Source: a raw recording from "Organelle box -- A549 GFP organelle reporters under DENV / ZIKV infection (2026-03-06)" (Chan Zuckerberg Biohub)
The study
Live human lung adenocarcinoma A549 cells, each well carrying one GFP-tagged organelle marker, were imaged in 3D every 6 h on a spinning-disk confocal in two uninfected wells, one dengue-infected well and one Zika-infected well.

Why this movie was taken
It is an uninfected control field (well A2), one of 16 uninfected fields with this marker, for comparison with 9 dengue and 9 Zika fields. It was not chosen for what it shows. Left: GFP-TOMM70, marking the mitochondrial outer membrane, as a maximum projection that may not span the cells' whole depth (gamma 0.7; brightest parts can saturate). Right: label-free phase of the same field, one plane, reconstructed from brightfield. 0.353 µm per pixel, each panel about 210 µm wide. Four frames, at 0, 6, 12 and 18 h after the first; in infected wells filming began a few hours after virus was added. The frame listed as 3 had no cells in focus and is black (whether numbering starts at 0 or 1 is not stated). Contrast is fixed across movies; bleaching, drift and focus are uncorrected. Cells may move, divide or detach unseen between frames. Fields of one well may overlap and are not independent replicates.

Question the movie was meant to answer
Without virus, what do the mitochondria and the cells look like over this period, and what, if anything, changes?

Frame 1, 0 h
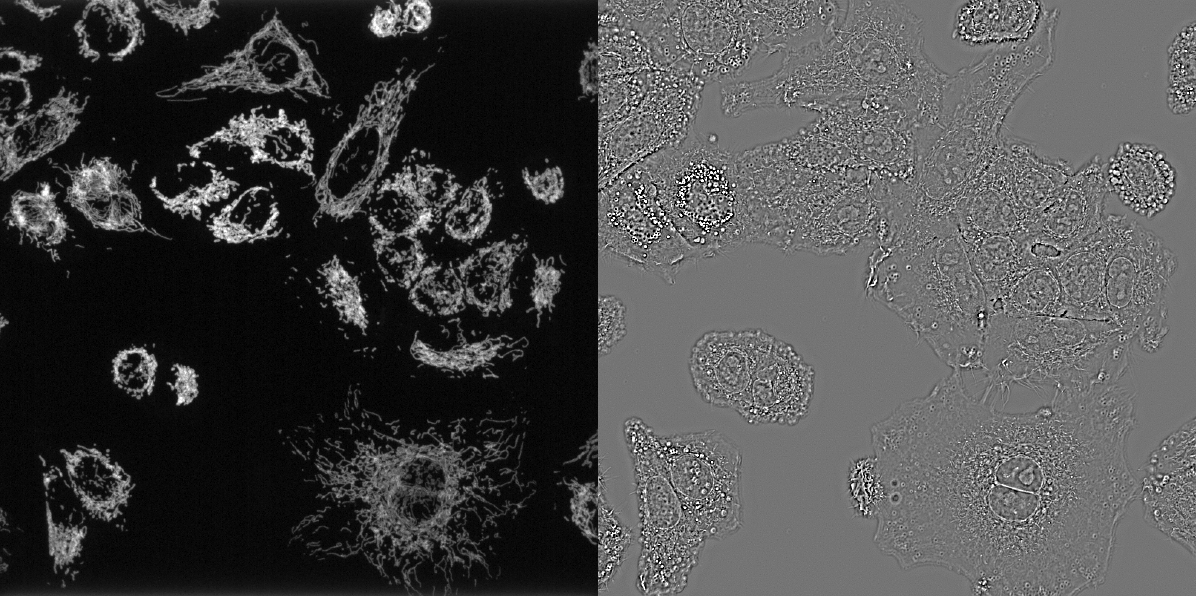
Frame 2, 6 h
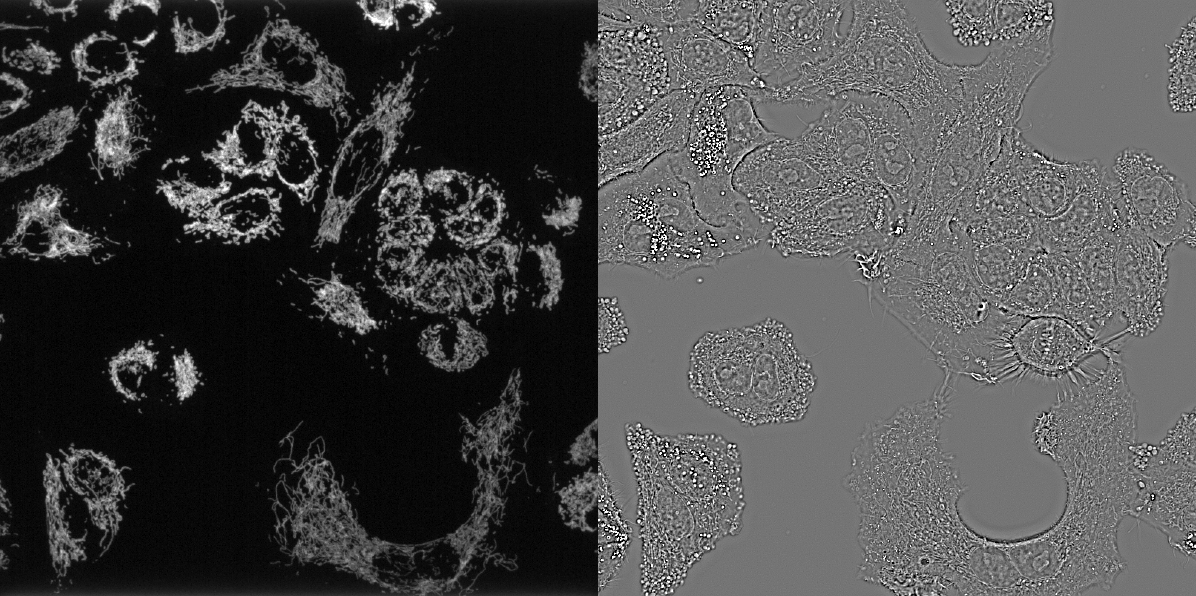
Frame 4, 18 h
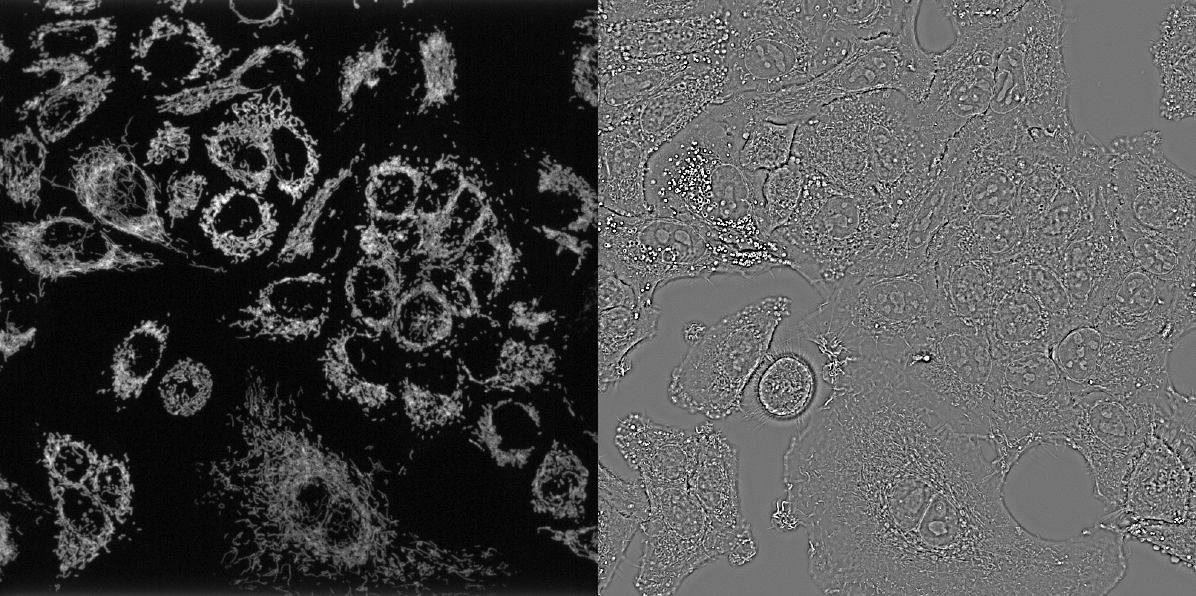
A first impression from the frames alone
A flat cell empties its own centre and survives, and the opening becomes a rounder, smooth-rimmed clearing. Seen: at 0 h the giant cell covers this substrate, with its nuclei there. At 6 h the same place is bare, with the nuclei in the base of a crescent and the two arms still reaching the island. At 18 h the cell is flat again, and a smaller, nearly round clearing overlaps the earlier gap. Known: adherent sheets and very flat endothelial cells can open dewetting-like holes whose rims are rounded by actomyosin or membrane tension. Inference: the opening may have begun as a detached edge or as a hole through thin cytoplasm, then been shaped by line tension. Losing the nuclear region, normally the thickest part, is unusual. Ordinary retraction during migration could also give this shape, and the 6 h interval hides how it started.

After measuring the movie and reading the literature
A flat cell withdraws one edge, then respreads
In an uninfected culture, one very large two-nucleus cell pulled back the edge facing its neighbour, widening a small gap already visible at the start into a deep bay, and 12 hours later was flat again beside a smaller round gap between cells.

Cause and mechanism are untested: there is one event in one cell, 6-12 h between usable frames, and no actin, myosin or membrane label.

What is seen. The giant, flat, two-nucleus cell in this uninfected field vacates the ground on which its nuclei lay. At 0 h that area holds the nuclei and dense mitochondria; at 6 h its phase texture and GFP match open glass. The same measure detects the cell's thin periphery: 32 periphery windows and 20 gap windows do not overlap, although the glass sample itself had an outlier. The paired nuclei lie at the base of a crescent at 6 h and in a flat cell at 18 h. Drift is about 1.5 µm. Because the projected GFP and the single-plane phase agree, projection is unlikely to have made the bay.

What the first reader missed is at 0 h. A gap of 56-87 µm² already separates the cell's upper edge from its neighbour. It lies almost wholly (99.5%) within the 6 h gap, whose lower rim is 41-42 µm further down. The bay ends at that neighbour, which is rounded with retraction fibres and probably in metaphase. The simplest account is that a free edge withdrew across the cell's former centre; no hole inside the cell is needed.

A check against my own first reading: the mid-left edge hardly moved, but the lower-left edge gained about 389 µm². The cell was shifting as well as withdrawing, as in ordinary movement.

The 6 h rim is close to a circle of radius 18 µm. Circular concave edges under line tension are known (PMC8391736), but tension is inferred from shape alone. A dewetting hole is unlikely: the opening borders another cell and is larger than tunnels described in endothelium (PMC5490010).

The 18 h clearing lies between several cells. Only 45% of it overlaps the earlier gap, 80% of which is re-covered. It may be the shifted remnant or a new gap.

Elsewhere, 0 of 5 movies showed a cell emptying its nuclear region by eye, and the one similar large cell followed, in a Zika well, showed none in 4 frames. Gaps between cells are common: 3 of 5 movies, and all 8 patches inspected appear bordered by two or more cells.

Whether the neighbour's rounding helped is open; the gap came first. This is a large instance of familiar edge retraction and respreading. Minute-scale filming with an actin label would show how the edge left.

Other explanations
1. The neighbour's mitotic rounding triggered or helped the withdrawal (about 25%; a sub-case of the best explanation). For: the cell facing the gap is rounded with retraction fibres at 6 h; mitotic cells weaken substrate adhesion and strengthen adhesion to neighbours (PMC10104879). Against: the gap came first; order within 6 h unknown; the giant edge moved away from the neighbour; the cell also advanced on the other side; 1 event of 1.
2. A dewetting-like hole through the cell (about 4%). For: round rim; not filmed for 6 h. Against: a gap already at the edge; the 6 h opening borders another cell; the nuclear region is not thin. About 46 µm equivalent diameter exceeds transendothelial tunnels, about 10 µm in radius (text) or diameter (figure legend) in PMC5490010.
3. Thin cytoplasm still covering the gap (about 3%). Against: no overlap between gap and thin-periphery windows. A film below the detection of phase cannot be ruled out.
4. Drift, focus or replaced cell (about 2%). Against: drift about 1.5 µm; mid-left outline unchanged; paired nuclei with dim, long mitochondria at all three times. Identity at 18 h rests on this likeness.
5. Active migration without tension: not separable from the best explanation, and favoured slightly by the lower-left advance.

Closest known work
Nearest: PMC8391736 (opened at passages). U2OS cells form circular concave arcs between adhesions, described by line and surface tension. Same: concave, near-circular free edge of one cell. Differs: micropatterns, actin and myosin imaged, no 41 µm withdrawal and recovery. Left as new: only the size of this instance, in one A549 cell.
PMC12527913 (opened at passages): concave edges of epithelial gaps and colonies carry actin bundles and purse-string movement. Differs: multicellular MDCK edges mainly.
PMC5490010 (opened at passages): dewetting tunnels limited by an actomyosin cable. Same: round, reversible. Differs: toxin-treated endothelium, smaller, inside one cell.
PMC10104879 (opened at passages), PMC7614879 (opened at passages): mitotic adhesion, retraction fibres, respreading. Neither, in the passages read, describes a neighbour's edge withdrawing.
PMC4910015 (opened at passages): edge retraction of the dividing cell itself.
PMC13469578 (abstract only): spontaneous holes in monolayers. Differs: collective, modelled.

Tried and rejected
Whole-image phase correlation for drift was inconsistent because cells moved; speck voting replaced it. The row scan of outer edges was unusable at 18 h and for most right-side rows, where neighbours touch the cell. The 18 h 'open bg' box in a check fell on a cell and was discarded. The 0 h gap was missed by the 400 px size filter of a check and measured in a check. My claim that the outer edges stayed anchored was dropped after a check.
Could processing have made it? GFP is a maximum projection that may not span the cell's depth and phase is one plane, so either alone could miss material out of plane. Both are empty in the gap and both show the nuclear region displaced, which makes this unlikely. There is no time averaging. Sparse frames, not processing, limit the reading.

